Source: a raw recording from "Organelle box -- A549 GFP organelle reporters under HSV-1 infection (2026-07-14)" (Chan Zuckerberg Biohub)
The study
Live A549 human lung adenocarcinoma cells, each well carrying one GFP-tagged organelle marker, are left uninfected or infected with mCherry-tagged herpes simplex virus 1 (HSV-1) at MOI 3 and imaged on a spinning-disk confocal every 3 h.

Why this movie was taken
It is one of many fields collected to follow organelle reporters with and without infection; nobody chose it for what it shows. This is an infected well; uninfected wells A1 and B1 are the controls for this marker. Four panels show one field: top left, GFP-tagged NCLN (endoplasmic reticulum marker), maximum projection that may not span the cells' whole depth; top right, label-free phase, one plane; bottom left, virus mCherry, which fills infected cells, one plane; bottom right, Hoechst (DNA), one plane. There are 7 frames, at 0, 3, 6, 9, 12, 15 and 18 h after virus was added; 0.351 µm per pixel. Fluorescence uses fixed contrast with gamma 0.7, and the brightest parts can saturate. Bleaching, drift and focus are not corrected. Cells can move, divide or detach unseen between frames.

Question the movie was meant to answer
Do the ER reporter, cell shape, viral signal and DNA stain change over 18 h after virus is added, and if so when and in which cells?

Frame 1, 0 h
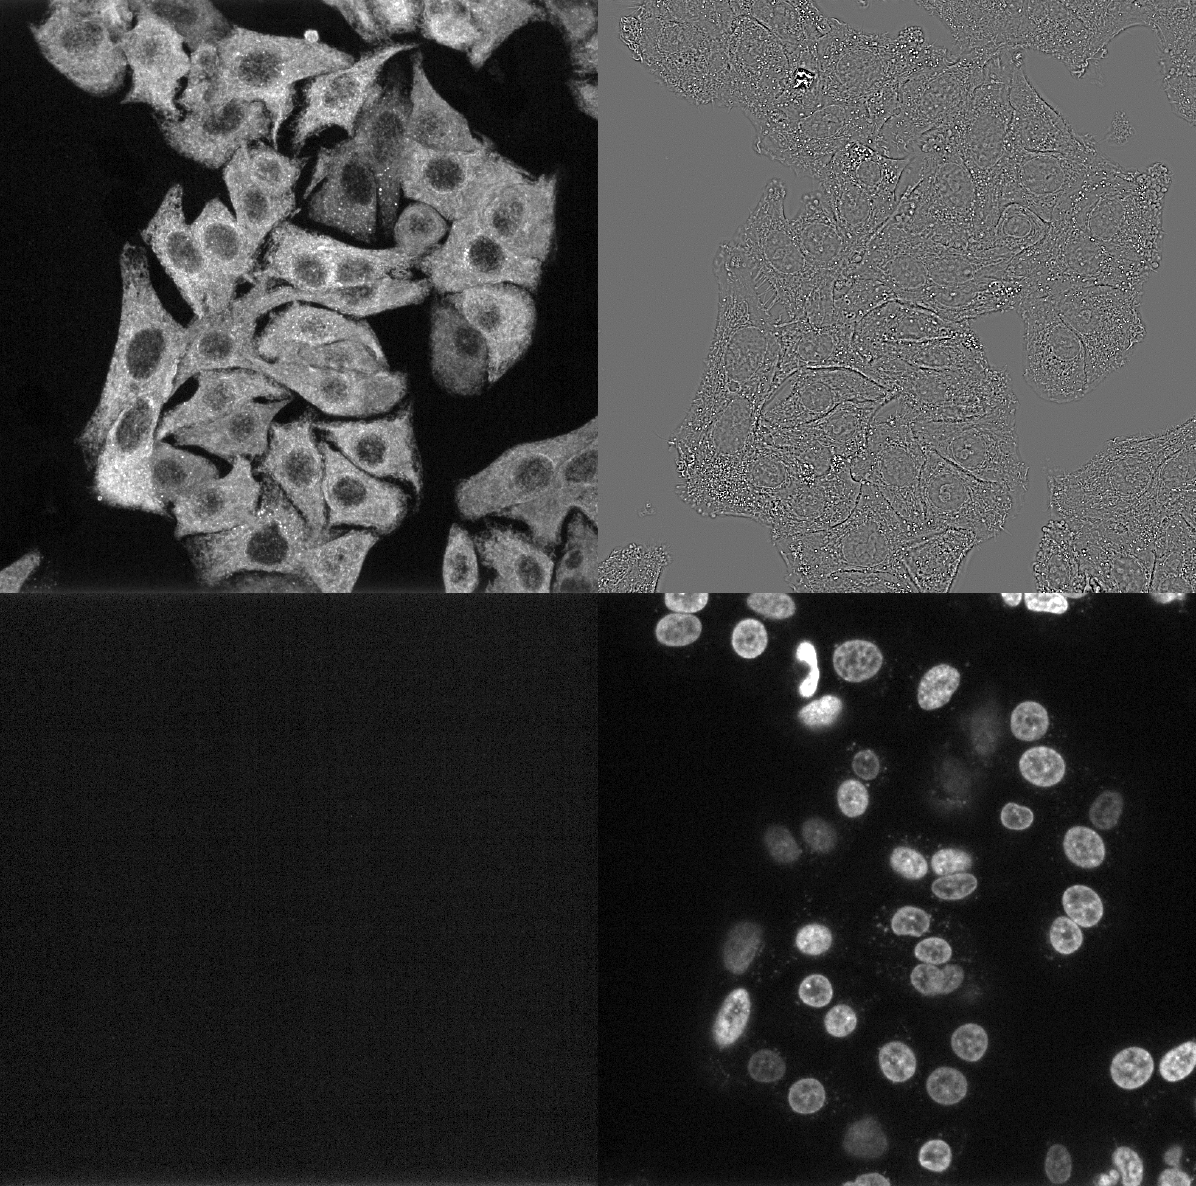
These are A549 lung epithelial cells in flat, adherent islands, and the experiment asks how their endoplasmic reticulum fares as HSV-1 takes them over. NCLN (nicalin) is an ER membrane protein that works with the Sec61 translocon to help insert multi-spanning membrane proteins. It therefore marks the ER network and the outer nuclear membrane continuous with it. HSV-1 is known to depend on both compartments: it replicates its DNA in the nucleus, its capsids leave through the nuclear envelope, and its glycoproteins are made in the ER.

At 0 h the cells look as they should before viral genes are expressed. NCLN fills the cytoplasm with a fine texture, traces a rim around some nuclei and is excluded from nuclear interiors; its level varies between cells, probably through unequal reporter expression. Phase shows spread cells in contact with neighbours. Most nuclei are smooth ovals with textured chromatin and darker, probably nucleolar, areas; the faintest may simply lie outside the Hoechst plane. One cell near the top has very bright, compact, bent DNA beneath a high-contrast phase feature, so it is either dividing or dying, and too early for viral damage. No mCherry is detectable, which means no reporter has accumulated yet, not that virus is absent.

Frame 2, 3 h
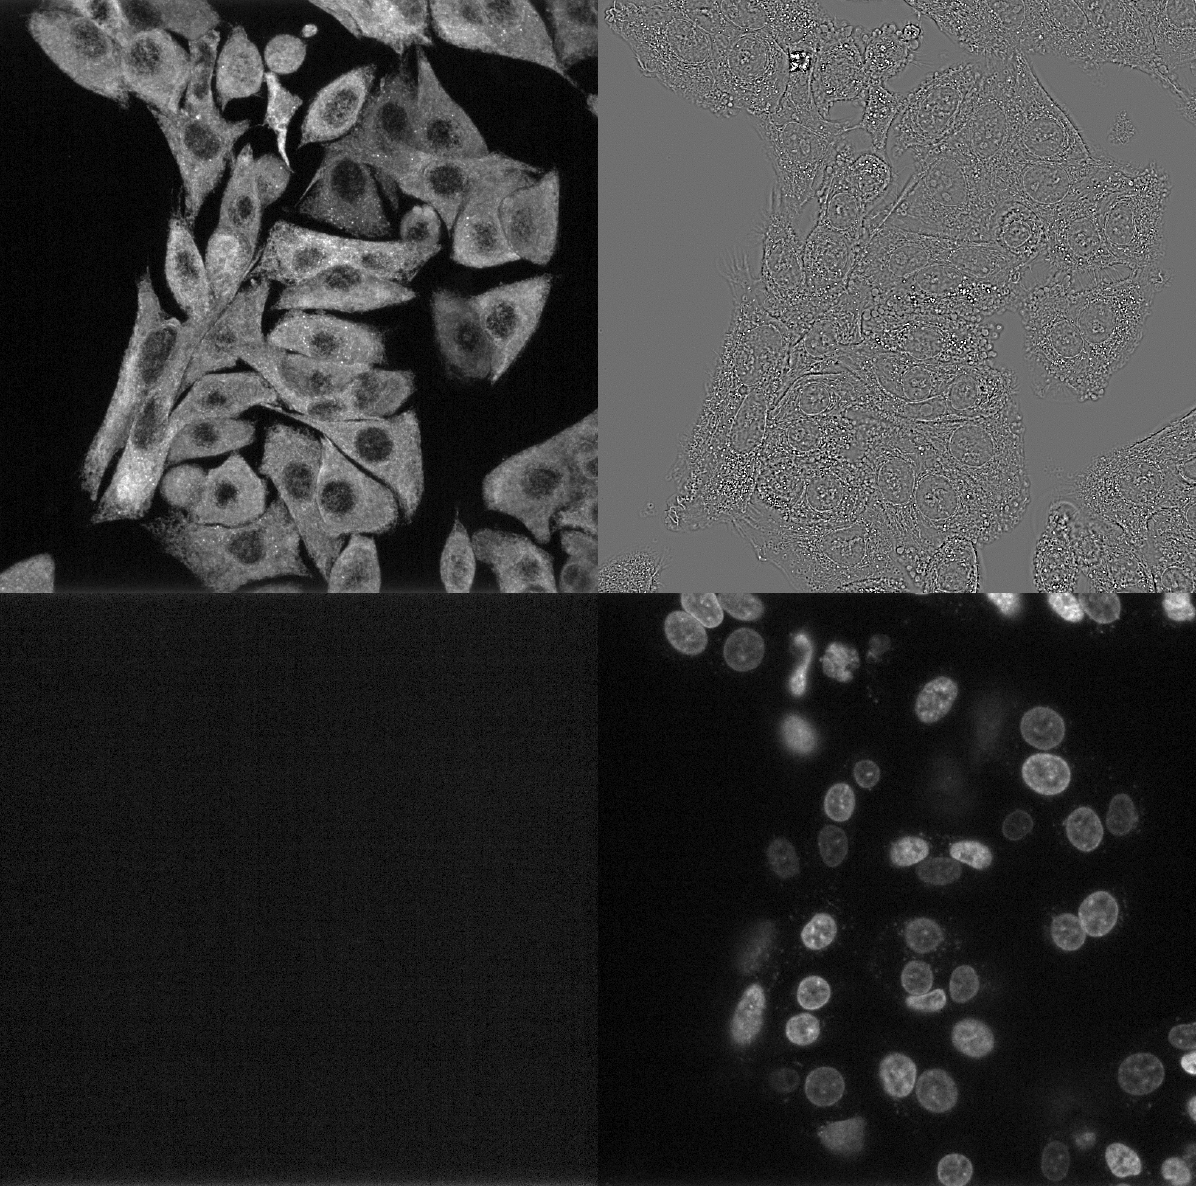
The cells are drawing in before any virus reporter is detectable. Many have changed from broad, ragged-edged spreads to compact, smooth-edged ovals or spindles, and NCLN-free gaps have widened between neighbours. Several are rounded, including one in the lower left of the main island. Phase still shows most of the island joined, so the ER may be leaving thin margins as well as whole cells contracting. NCLN looks smoother and more even, and its nuclear shadows are smaller or blurrier in several cells, probably because ER in thicker cells overlies the nucleus in projection. That need not mean ER loss.

HSV-1 is known to begin expressing its early genes within hours, and cell rounding with loss of cell contacts is its classic cytopathic effect (PMC10317221). The NCLN-covered area here has fallen from 62 to 58% of the field, whereas in uninfected wells imaged the same way cells stay flat and cover more ground over these 3 h. Imaging or ordinary motility is therefore a poor explanation, and exposure to virus is the likely cause, although no single cell can yet be called infected.

The compact, bent DNA noted at 0 h persists under its high-contrast phase feature, favouring a dying cell over mitosis.

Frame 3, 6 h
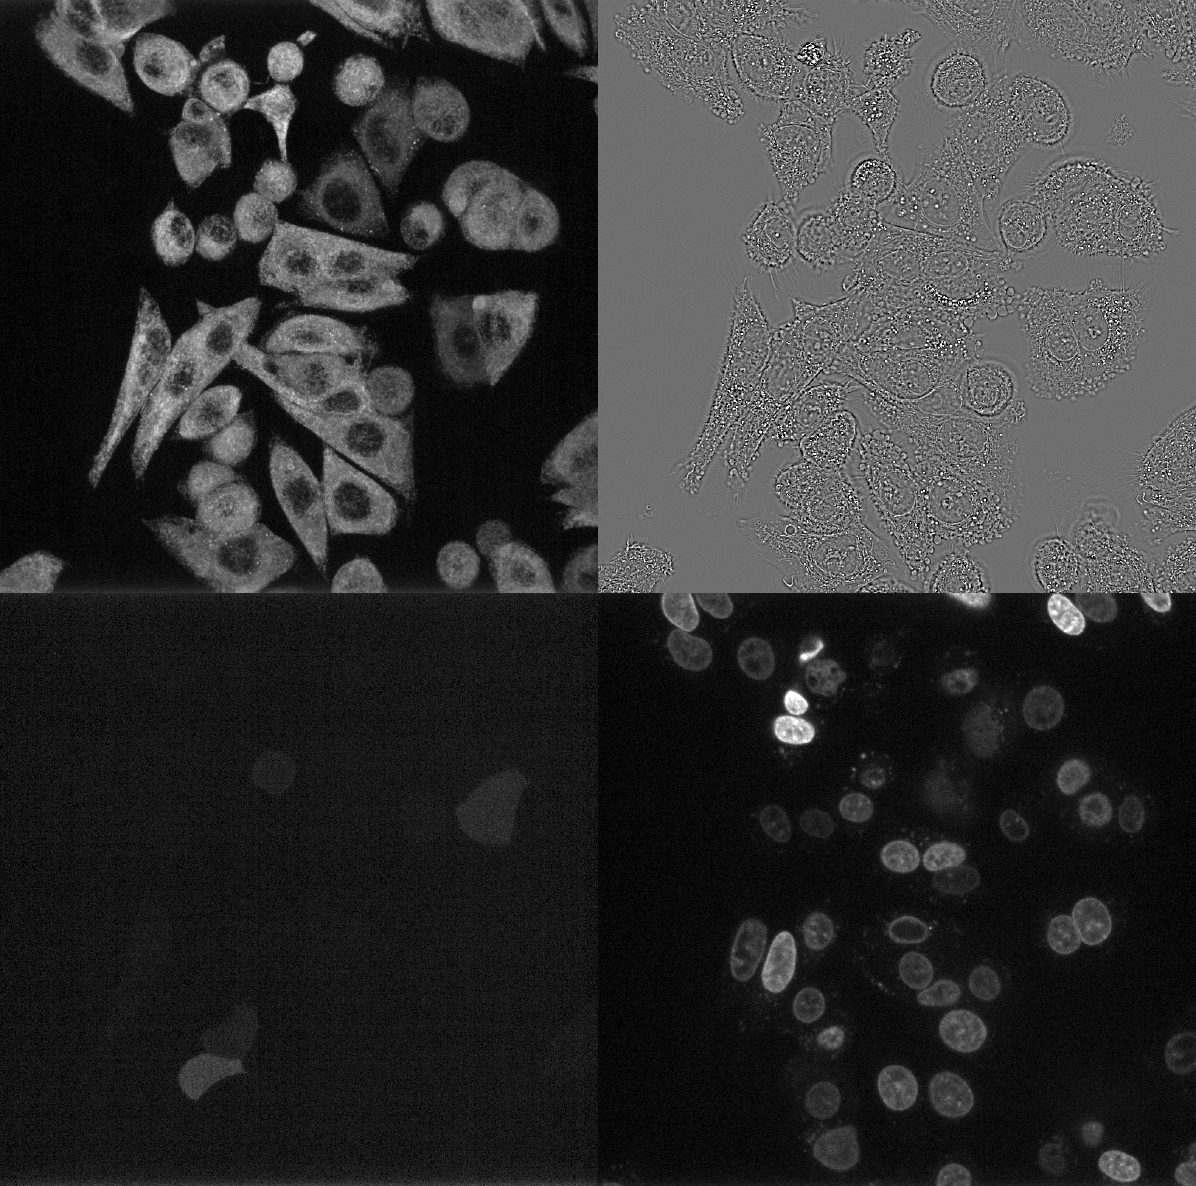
Infection has reached the point of making viral protein in a few cells: faint mCherry now fills about four. One lies in the tight cluster on the island's right, one is a ball in its upper centre, and two sit at its lower left. All four are rounded or belong to rounded groups in the NCLN channel, although a trace is also just visible in an elongated cell on the left. Many equally round cells show no mCherry, so rounding does not track detectable reporter. Uninfected wells show no such wave of rounding, so viral activity below detection, or an effect of virus on cells that do not yet express the reporter, is more likely than general stress.

Rounding has spread quickly but unevenly, with balls beside spindles and polygonal cells, and NCLN now covers 44% of the field, down from 58% at 3 h. Phase still shows cytoplasm in some NCLN-free gaps, supporting ER withdrawal from thin margins. NCLN remains continuous in most cells, and its loss over rounded nuclei fits ER overlying them in projection.

One central nucleus now has a Hoechst rim and a dim interior, possibly chromatin pushed outward by a viral replication compartment, although its cell lacks mCherry. The suspected dying cell's DNA is now a compact crescent. Of two very bright nuclei below it, the larger was already as bright at 0 h and is still textured, so its brightness is no sign of condensation.

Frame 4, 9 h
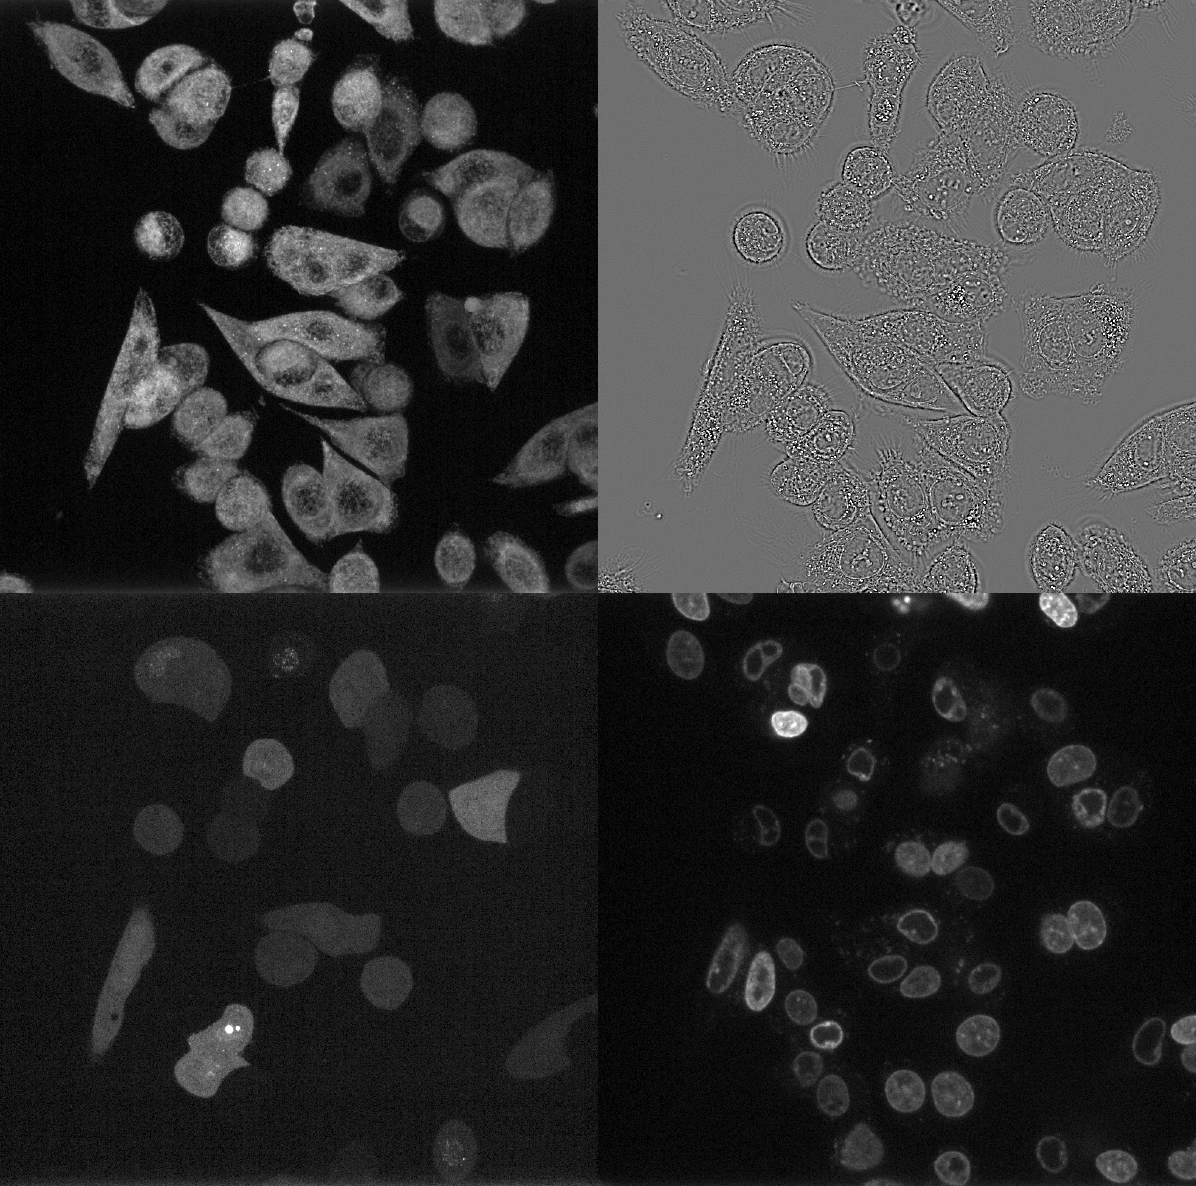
Infection has spread through much of the field, with viral protein now accumulating and nuclei being rebuilt in the same cells. mCherry has risen from about four cells to about twenty at unequal levels, brightest in the lower-left pair and the right-hand cluster cell that led at 6 h. Many positive nuclei now show a thin Hoechst rim around a dim interior, which fits viral replication compartments pushing chromatin outward. In other cells these two changes are known to go together (PMC6832731). The central nucleus hollowed at 6 h now lies in an mCherry-positive cell, strengthening that reading. Nearby nuclei without mCherry mostly stay textured. In several positive cells, mCherry puncta overlie the nucleus, possibly viral protein gathering at replication or assembly sites.

Several balls negative at 6 h are now positive, supporting early viral activity in them, though a positive spindle and some negative round cells show the link is loose. NCLN persists in infected cells. In a few balls it masses beside the displaced nucleus and is lacy over it, suggesting ER crowding rather than loss. The dying cell's crescent is gone from its place; bright DNA clumps beneath a high-contrast phase body at the island's upper edge may be its remains.

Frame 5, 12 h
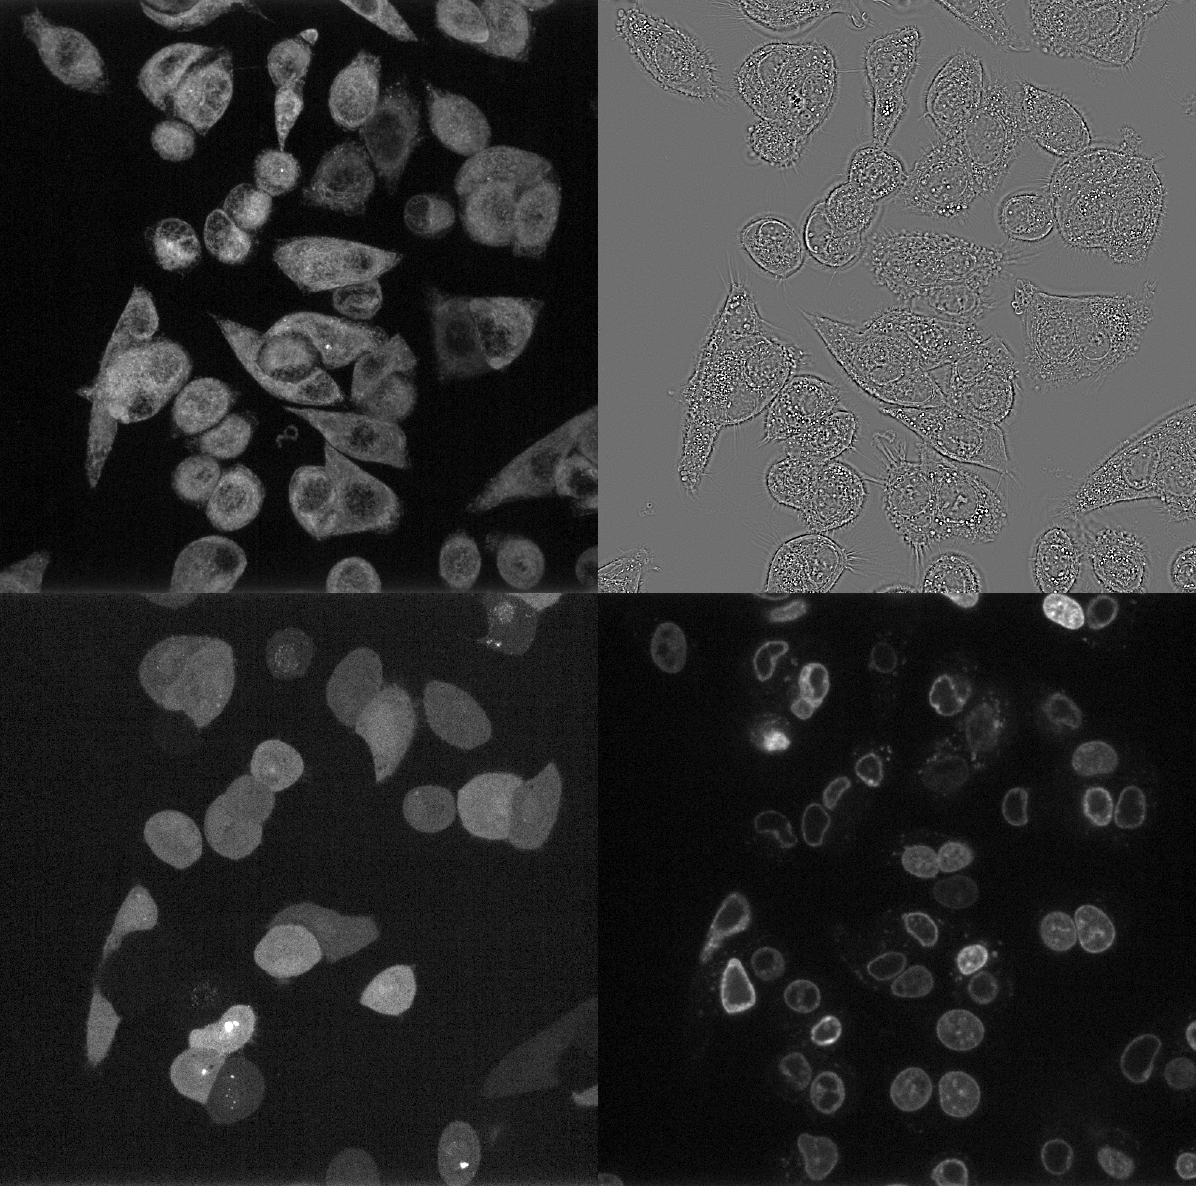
Infection is moving from patchy onset to widespread viral expression. mCherry has risen in most cells that had it at 9 h and now appears in nearly thirty, including further cells in the right-hand cluster. Chromatin remodelling is spreading too. The nucleus beside the left spindle, textured at 9 h, now has a Hoechst rim and dim interior although its cell has at most a trace of mCherry, supporting the idea that replication compartments can form before the reporter is clearly seen. The flat central, right-hand and lower pairs remain mCherry-negative with textured nuclei, so they are probably uninfected or behind.

In one lower-left cell, puncta overlie the nucleus without obvious diffuse mCherry, so viral assemblies may be visible before the cell fills.

NCLN persists but is coarser in several infected balls, with nuclei showing as clearer voids, suggesting ER rearrangement. Some balls have become oval or pointed, so rounding is partly reversible. In the upper-left cluster, a cell with barely detectable mCherry bulges out as a ball with smeared, bright DNA. Its nucleus has stained strongly since 0 h and was still textured at 9 h, so brightness alone does not show death; the smear may be a nucleus moving or lying partly out of plane.

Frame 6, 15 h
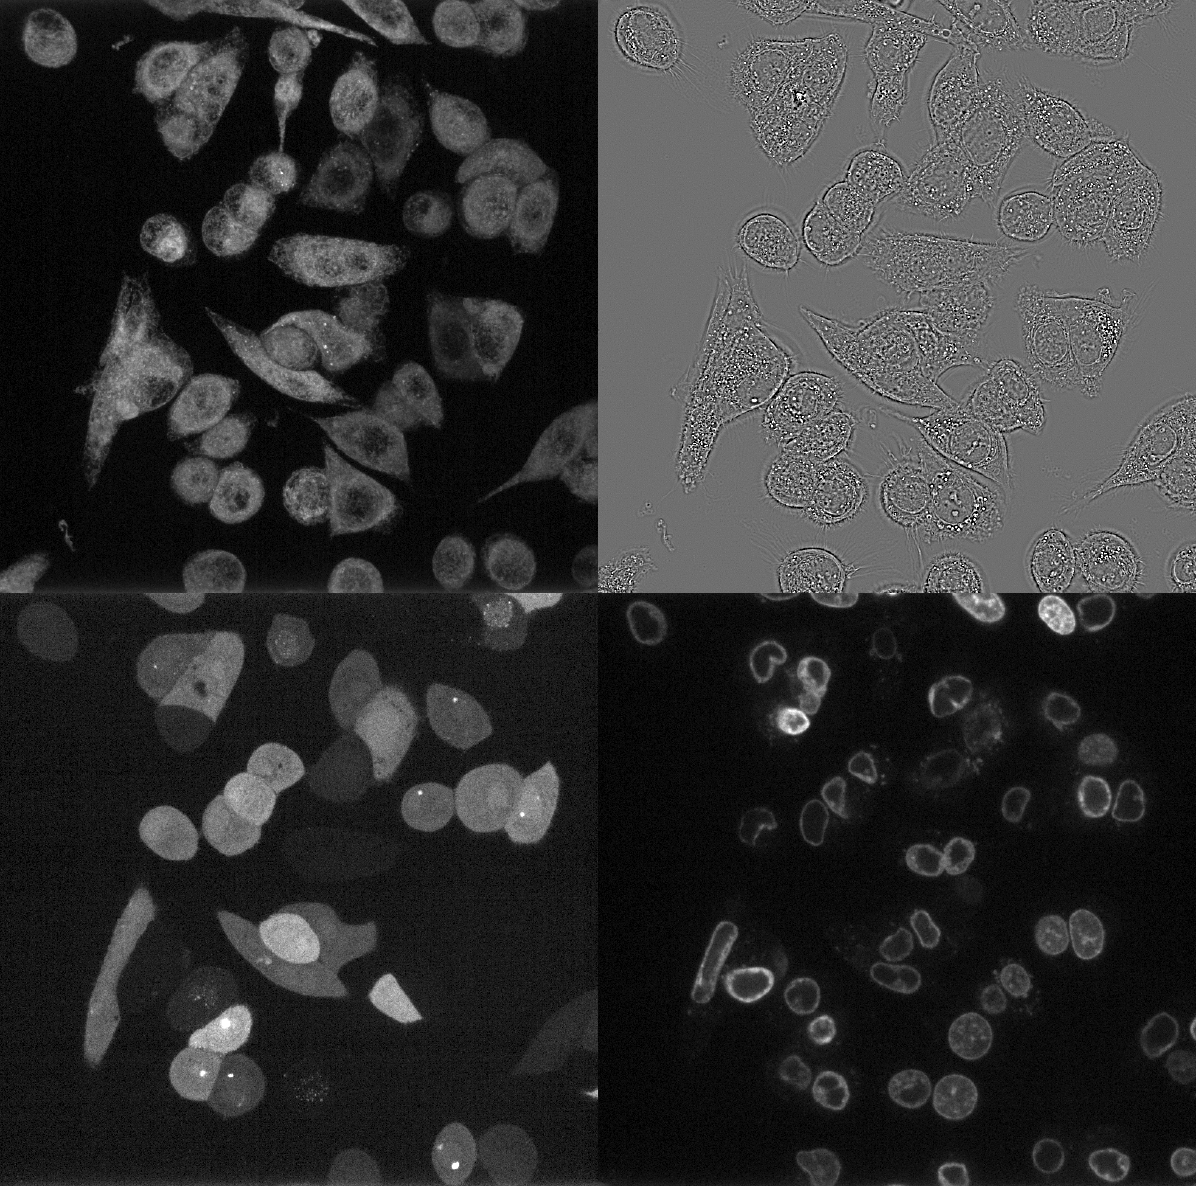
The infection is now catching up in cells that lagged, and several show the sequence of takeover. The elongated cell at the top left, mCherry-negative with a textured nucleus at 12 h, has rounded up, gained faint mCherry and acquired a Hoechst rim around a dim interior. The flat central pair of nuclei has hollowed with barely detectable mCherry while staying spread, so it was behind, not spared, and remodelling does not require rounding. The puncta-first lower-left cell has since gained faint diffuse mCherry, so puncta can precede filling. The central spindle has hollowed its nucleus and filled within this one interval, leaving their order unresolved. The bulging upper-left cell has settled back against its neighbours with more mCherry, and its strongly stained nucleus now has a bright rim around a dim interior, which fits ongoing infection rather than death and extrusion. Puncta now also overlie a nucleus in the lower pair, where NCLN is coarser. The flat right-hand pair still looks textured and negative.

Discrete bright foci are present in several cells already filled with mCherry, possibly concentrated viral protein. NCLN persists in every infected cell, so the ER is reorganised rather than destroyed, but its signal per covered area has fallen about 45% since 0 h against roughly 13–22% in uninfected fields. Bleaching alone therefore does not account for the dimming.

